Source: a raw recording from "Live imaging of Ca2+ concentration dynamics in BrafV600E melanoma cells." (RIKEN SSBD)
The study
The authors ask what triggers Ca2+ transients in mouse tumour cells, used as a proxy for prostaglandin E2 secretion. They combine intravital two-photon imaging of tumours, recordings of cultured cells and whole-mouse bioluminescence.

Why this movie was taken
It is one of several intravital recordings made under different host conditions. A subcutaneous tumour of parental BrafV600E melanoma cells expressing GCaMP6s is imaged at 930 nm in a skin flap of an anaesthetised C57BL/6N mouse given clodronate liposomes 3 days and 1 day before implantation to deplete macrophages. Tumour age is not recorded. No stimulus or drug is recorded during the movie. Green: GCaMP6s, brighter when cytosolic Ca2+ rises; steady brightness can also reflect expression level or autofluorescence. Blue: second-harmonic signal, mainly collagen. Channel identities are inferred. 21 frames, one every 60 s, 0 to 1203 s; 0.828 µm per pixel, field about 424 µm wide. Each frame is a maximum projection of 3 planes 5 µm apart. Events under a minute can be missed or fill one frame only. There is no motion correction, so tissue shifts, focus drift, streaks or doubled edges can occur.

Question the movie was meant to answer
Do tumour cells show Ca2+ transients in a host treated to deplete macrophages, and if so how often and where?

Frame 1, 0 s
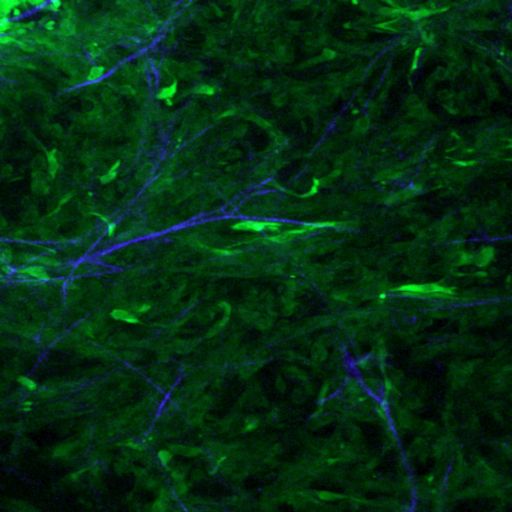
BrafV600E melanoma cells here form a living, perfused tumour threaded by collagen. A tumour cell normally keeps cytosolic Ca2+ low by pumping it out or into the ER; channel opening or ER release raises it for seconds to minutes, and GCaMP6s brightens. In other cells, such rises activate cytosolic phospholipase A2, which frees arachidonic acid for COX enzymes to make prostaglandin E2, hence the use of Ca2+ as a proxy for secretion. Clodronate liposomes kill the phagocytes that engulf them, so the recording asks whether tumour cells still signal when macrophages are depleted; the depletion itself cannot be seen here.

At the start, most of the tumour shows dim, packed cell bodies, consistent with resting Ca2+. A scattered minority is much brighter: some compact, others spindle-shaped and stretched along the collagen bundles, as if the matrix guides their shape. A dense, very bright patch occupies one corner of the field. These cells may be in a Ca2+ rise, but stronger sensor expression, or autofluorescence from stromal or dying cells, would look the same in one frame. Cells that dim or newly brighten within a few minutes would reveal transients; persistently bright ones would more likely reflect expression or autofluorescence, although sustained high Ca2+ would remain possible.

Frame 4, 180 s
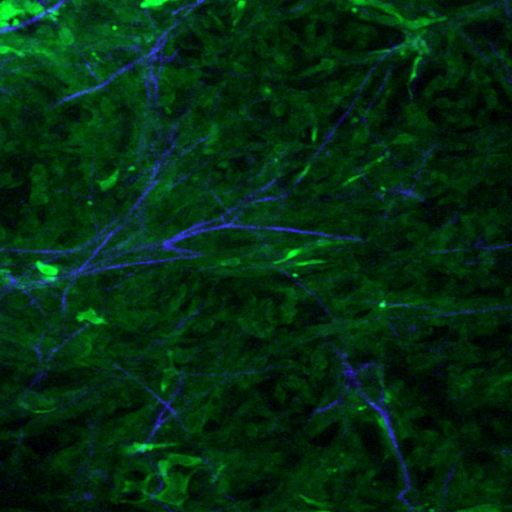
Individual melanoma cells are undergoing asynchronous Ca2+ transients despite the clodronate treatment. Most cells that were bright at the start, including the spindle cells beneath the central collagen bundle, lost over half their extra signal within a minute, while other cells lit up, many for a single frame. An angular pair beside the Y-shaped fibre at the lower right brightened at 60 s and had faded by 120 s. By 180 s, slender cells under the central bundle are bright again, perhaps some of the same ones, and a small group glows near the lower edge. The collagen shifts and distorts but stays in view, so focus drift alone cannot explain so many on-off changes.

Such brief, scattered rises probably reflect local channel opening or ER release followed by pumping; no wave between neighbours can be resolved at one frame a minute. The core of the corner patch and the spot at a fibre tip stay bright, favouring autofluorescence, high expression or sustained Ca2+. Strands along the patch's lower margin flare only at 120 s, so active cells border it. Ongoing signalling suggests that abundant macrophages are not required, though residual ones may remain.

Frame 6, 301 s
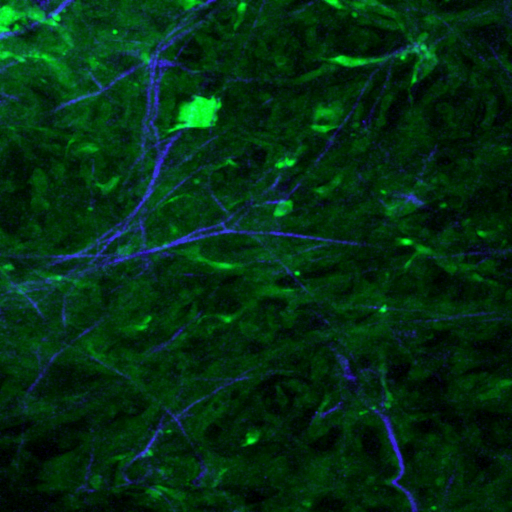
The melanoma cells keep firing Ca2+ transients, and some activity now appears in adjoining cells. A chain of cells to the right of the central collagen bundle lit up together at 241 s and had largely faded by 301 s, with its inner end still bright. A shared local stimulus or Ca2+ passing between cells could explain this, and a wave could have crossed the chain between frames.

Near the lower edge, a branched cell brightened at 241 s and was back near baseline at 301 s, as its Ca2+ was presumably pumped away. The central spindle cells have also dimmed.

A compact body about 30 µm across, beside the upper branched collagen, has jumped from near-resting to very bright within a minute. It is a large cell or tight cluster, perhaps widened by tissue motion. This probably reflects strong Ca2+ entry or store release. A weaker signal at the same site had faded by 180 s, so the site may be firing for a second time; later decay would again favour a transient, whereas lasting brightness could mean Ca2+ overload in damaged cells.

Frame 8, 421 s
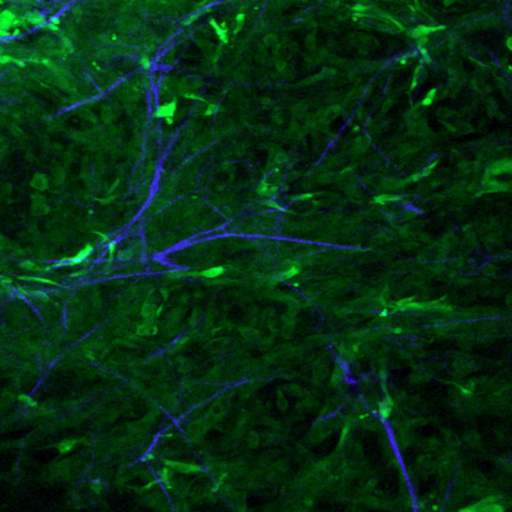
The large body beside the upper branched collagen has behaved like a transient, which argues against the lasting Ca2+ overload raised earlier. Its signal narrowed to a tailed cell by 361 s, and only a thin strand and small spot remain at 421 s, presumably as pumps cleared the Ca2+. The 30 µm size was probably exaggerated by tissue motion, since nearby collagen is also distorted. An angular cell closer to the collagen has now lit up to about six times its resting signal. It has the position and outline of the angular cell that was bright there at 0 s and had faded by 120 s, so one cell has probably fired twice, seven minutes apart. A signal passed from its neighbour is also possible, but minute sampling cannot show it.

Elsewhere, a line of adjoining cells below the central bundle lit up at 361 s and had faded by 421 s, a second case of neighbours active together. A spindle-shaped cell to the right also dimmed, while spindle cells under the bundle and others near the right edge brightened. Firing thus keeps moving among different cells and returning to some, with no sign of stopping, while the core of the corner patch stays bright.

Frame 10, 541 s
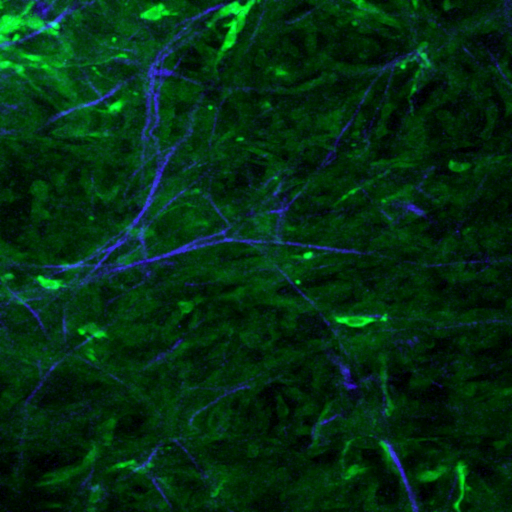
The melanoma cells keep taking turns to fire, and this interval catches a decay part-way. The angular cell beside the upper branched collagen is bright at 421 s, clearly dimmer at 481 s and near resting at 541 s, though the collagen beside it stays in view. That fits Ca2+ being cleared over one to two minutes by pumps into the ER and out of the cell; GCaMP6s itself releases Ca2+ within seconds (PMC5138832), too fast to account for it.

Fewer cells were bright at 481 s; by 541 s a new set had lit up, including several near the lower edge and an elongated group at the upper collagen bundle, where others were bright at 421 s. A spindle cell parallel to a fibre also switched on within a minute. Its dark oval centre is probably the nucleus, consistent with a cytosolic sensor and an intact cell.

Strands along the lower margin of the corner patch flare again, most strongly at 481 s, while its core stays bright, so active cells probably border or overlap it.

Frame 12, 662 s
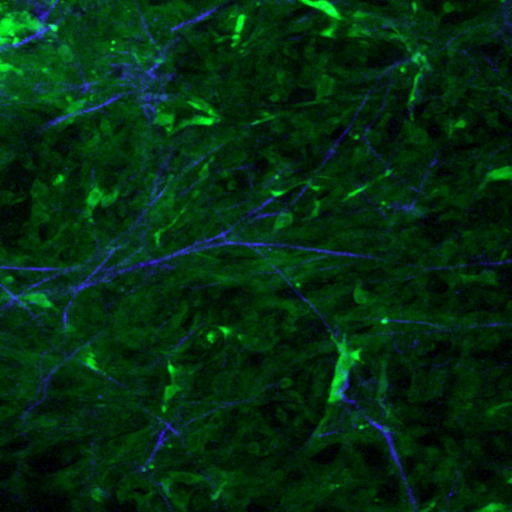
The melanoma cells are still firing more than ten minutes in, and some cells are now firing again. Most events last one frame. The spindle cell parallel to the fibre was near resting by 602 s, leaving only the persistent spot at the fibre tip, so its rise was a transient. An angular cell with a tail under the central bundle lit up at 602 s and was gone at 662 s, while the collagen above it stayed in view.

Right of the upper bundle, the blocky body with a slender strand that lights up at 602 s sits where the large body flared at 301 s. It again narrows to a tailed cell a minute later, repeating the earlier sequence. This suggests the same cell or small group releasing and then clearing Ca2+ five minutes on, although the upper bundle has changed appearance at 662 s and a shift in the imaged plane may contribute.

Beside the lower-right Y-shaped fibre, an elongated body about 55 µm long has brightened within a minute. It occupies the site of the angular cell that fired at 60 s, so this is probably a repeat ten minutes later. Slender cells beside it were moderately active at 602 s, which could reflect a shared local stimulus or chance.

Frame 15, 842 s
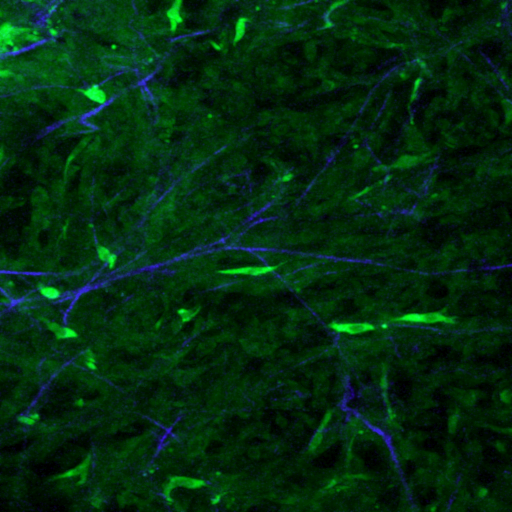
The melanoma cells are still firing at 14 minutes, and several are repeating. The 55 µm body near the lower-right fibre proved to be a transient: it had returned to near resting by 722 s while the fibre stayed in view. A large elongated cell right of the central bundle was bright at 722 s, faint at 782 s and gone by 842 s, again fitting clearance within one to two minutes. The same site fired at 361 s, six minutes earlier.

The angular cell beside the upper branched collagen also peaks again at 722 s, five minutes after its 421 s rise and to the same height, then fades over two frames as before. It is a different cell from the blocky body next to it that fired at 602 s.

By 842 s, two spindle cells lying end to end along one fibre have lit up together, flanking the persistent spot. One matches the position and shape of the cell that fired there at 541 s; the other lies where a spindle cell was bright at 0 s and, more weakly, at 421 s. Their different earlier timings suggest two separate rhythms that happen to coincide here, though a shared stimulus remains possible.

By contrast, an elongated cell near the upper edge stays bright in all four frames, suggesting sustained Ca2+ or high sensor expression.

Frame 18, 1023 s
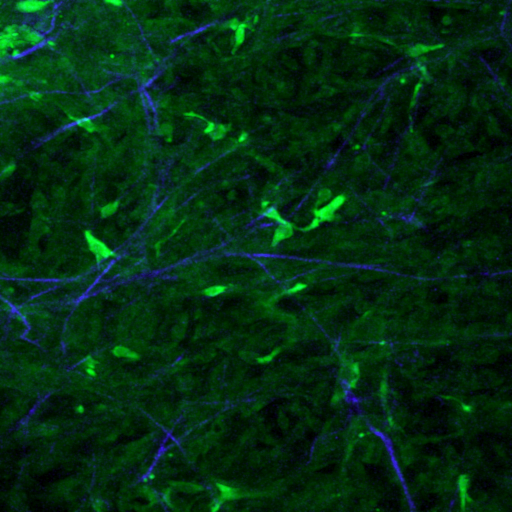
The melanoma cells are still firing at 17 minutes, and neighbours have again lit up together. By 1023 s two cells at the tip of the central collagen bundle and an elongated cell beyond them are bright, apparently linked by a thin curved process that is bright too; all were near resting at 962 s. If the process is a real contact rather than overlap in the projection, Ca2+ or a messenger might pass through it, but a shared stimulus such as released ATP would look the same. The cells are not obliged to fire together: one near the bundle tip rose at 301 s and weakly at 662 s without the process, and the process lit up at 0 and 361 s without that cell.

At the right edge, the outer end of the chain active at 241 s fired again at 902 s, as it had at 602 s, while the middle of the chain stayed near resting, so that earlier grouping was not fixed either.

The end-to-end spindle pair had faded by 902 s, leaving the persistent spot, so both were transients. An angular cell left of the central bundle lit up at 902 s, stayed bright at 962 s and is dimmer now, a longer rise than most, perhaps prolonged by continued Ca2+ entry; the same cell was moderately bright for the first five minutes. The elongated upper-edge cell remains bright after at least six minutes, strengthening the case for sustained Ca2+ or high expression.

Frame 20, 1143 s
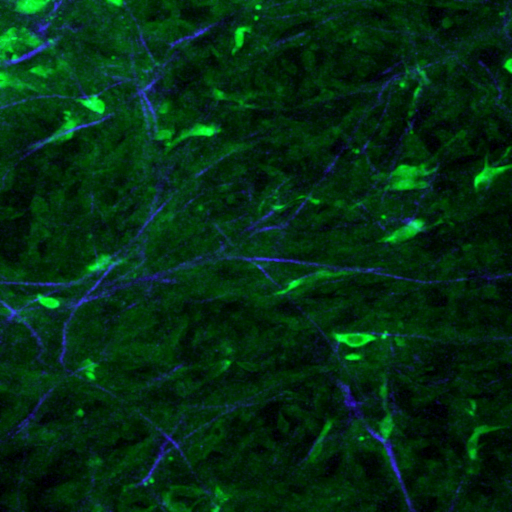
The melanoma cells are still firing at 19 minutes, and several now look like slow oscillators. By 1143 s a spindle cell with a dark nucleus has lit up on the fibre beside the persistent spot, from near resting at 1083 s. Its position and outline match the cell that fired at 541 and 842 s, so it has probably fired three times about five minutes apart. The elongated cell right of the central bundle brightened over two frames, its third rise after 361 and 722 s. The angular cell beside the upper branched collagen peaked at 1083 s, after 0, 421 and 722 s. Such spacing could reflect repeated IP3-driven store release and slow refilling; in uveal melanoma cells with mutant GNAQ/11, spontaneous Ca2+ spikes also recur about every five minutes (PMC12450637). Brief rises between frames may be missed.

A second angular cell across the branched collagen lit up with it at 1083 s and had faded by 1143 s, while an adjoining tailed cell brightened. That tailed cell's site fired before the angular cell in the earlier rounds (301 then 421 s, 602 then 722 s) and after it now, so a fixed relay between them is unlikely.

The process-linked group was near resting by 1083 s, confirming transients; a separate thin strand beside it is bright at 1143 s. The upper-edge cell stays bright.

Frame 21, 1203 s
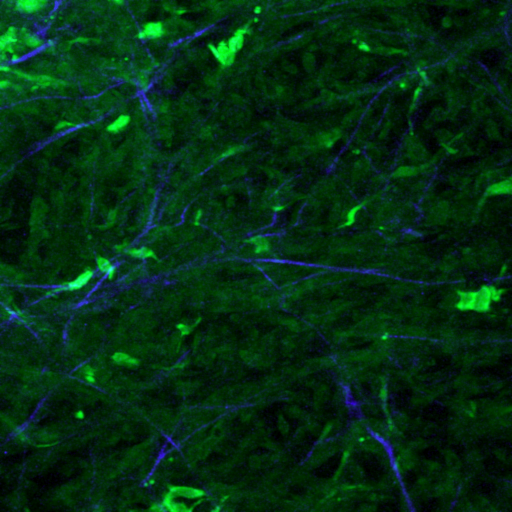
The melanoma cells are still firing as the recording ends at 20 minutes, and much of the activity is cells returning to earlier sites. The spindle cell beside the persistent spot is back near resting by 1203 s, with its fibre and the spot still in view, so this latest rise was also brief. The paired bright groups right of the central bundle have largely faded too, presumably as pumps cleared their Ca2+.

A blocky group about 40 µm wide has lit up below the far end of the long central fibre, on the site that fired at 241, 602 and 902 s. A branched cell at the lower edge is bright for a third time, after 241 and 722 s. Several cells glow along the collagen at the left, two of them at sites active at 421 s. Different sites thus return at intervals of about five to eight minutes, as expected if each cell needs time to refill its stores, though an external rhythm is possible. The upper-edge cell remains bright as a cell against it lights up; their jagged outlines probably reflect tissue motion.

Transients therefore persist across this tumour in a clodronate-treated host, mostly lasting a single frame. Whether macrophages alter their rate needs an untreated comparison, and prostaglandin E2 release was not measured here.

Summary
BrafV600E melanoma cells in this tumour repeatedly raised and lowered cytosolic Ca2+ from 0 to 1203 s, with no recorded stimulus. Most kept GCaMP6s dim, consistent with pumping Ca2+ out or into the ER, while a changing minority brightened, presumably through channel opening or ER release. About nine in ten rises at a given spot filled one frame and nearly all the rest two. The same sites then fired again: of 105 active sites, 84 fired at least twice and 49 at least three times, with a median interval of 6 min. An angular cell beside the upper branched collagen peaked at 0, 421, 722 and 1083 s, fading over two frames after each of the last three; a right-edge site fired at 241, 602, 902 and 1203 s. Neighbours sometimes lit up together, as at 241, 361 and 1023 s, but no tissue-wide wave was resolved. The core of the corner patch, a spot at a fibre tip and an upper-edge cell stayed bright for long periods, so they are not counted as transients. The tissue drifted steadily by about 34 µm, but its collagen landmarks mostly remained in view.

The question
The movie answers it partly. Tumour cells clearly show Ca2+ transients in a clodronate-treated host: 241–301, 301–421, 421–541, 662–722 and 1023–1083 s show cells dimming while nearby collagen stays visible. Activity was scattered across the field, along collagen and between fibres, and appeared throughout the 20 minutes. About 20 bright patches (10 to 29) stood above their own baseline per frame, with no steady rise or fall. Active sites typically fired about once every 6 min, a lower limit on frequency because sampling each minute misses short events; a rate per cell is not available, since silent cells were not counted. One movie from an NOG host shows similar brief firing with few repeats within four minutes and more after five, so the pattern does not require clodronate; another clodronate replicate was dominated by slow dimming and did not show it. The movie cannot confirm macrophage loss, measure prostaglandin E2, or show whether depletion changed the rate without matched controls.

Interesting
1. Cells across the tumour behave like slow, unsynchronised oscillators. Half of all intervals between firings were 5–7 min, against about 27% expected if firings were shuffled in time, and short intervals (3 min or less) were rarer than expected (14% against 35%), like a refractory period. A spindle cell beside the fibre-tip spot fired at 541, 842 and 1143 s; the spindle cell across the spot fired at 0, 421 (weakly) and 842 s, so the two keep different times. Store release and slow refilling could set the pace; spontaneous spikes about every 5 min occur in GNAQ/11-mutant uveal melanoma cells (PMC12450637). Confidence is high for recurrence, moderate for a 5–7 min period, low for mechanism. Faster imaging with SERCA, IP3-receptor or Gq inhibition would test it.

2. Adjoining cells lit up together, including a group apparently joined by a bright process at 1023 s. This could mean gap-junction relay, shared ATP or coincidence. Across the movie, active patches were no closer together than expected from shuffled timing, and several neighbours fired separately at other times, so coincidence of independent rhythms explains much of it. Confidence is low for coupling, though rare pairs cannot be excluded. Second-scale imaging with gap-junction or P2 receptor blockers would separate these.

3. Several strong transients occurred in cells lying along collagen (662, 842, 1203 s), so matrix tension might open mechanosensitive channels such as Piezo1. About 34% of active patches lay within 10 µm of a prominent fibre against 25% of the field, barely above chance, and repeated firing by the same cells inflates the count. Confidence is low. All cells' distances, including silent ones, should be measured, then Piezo1 knocked out.

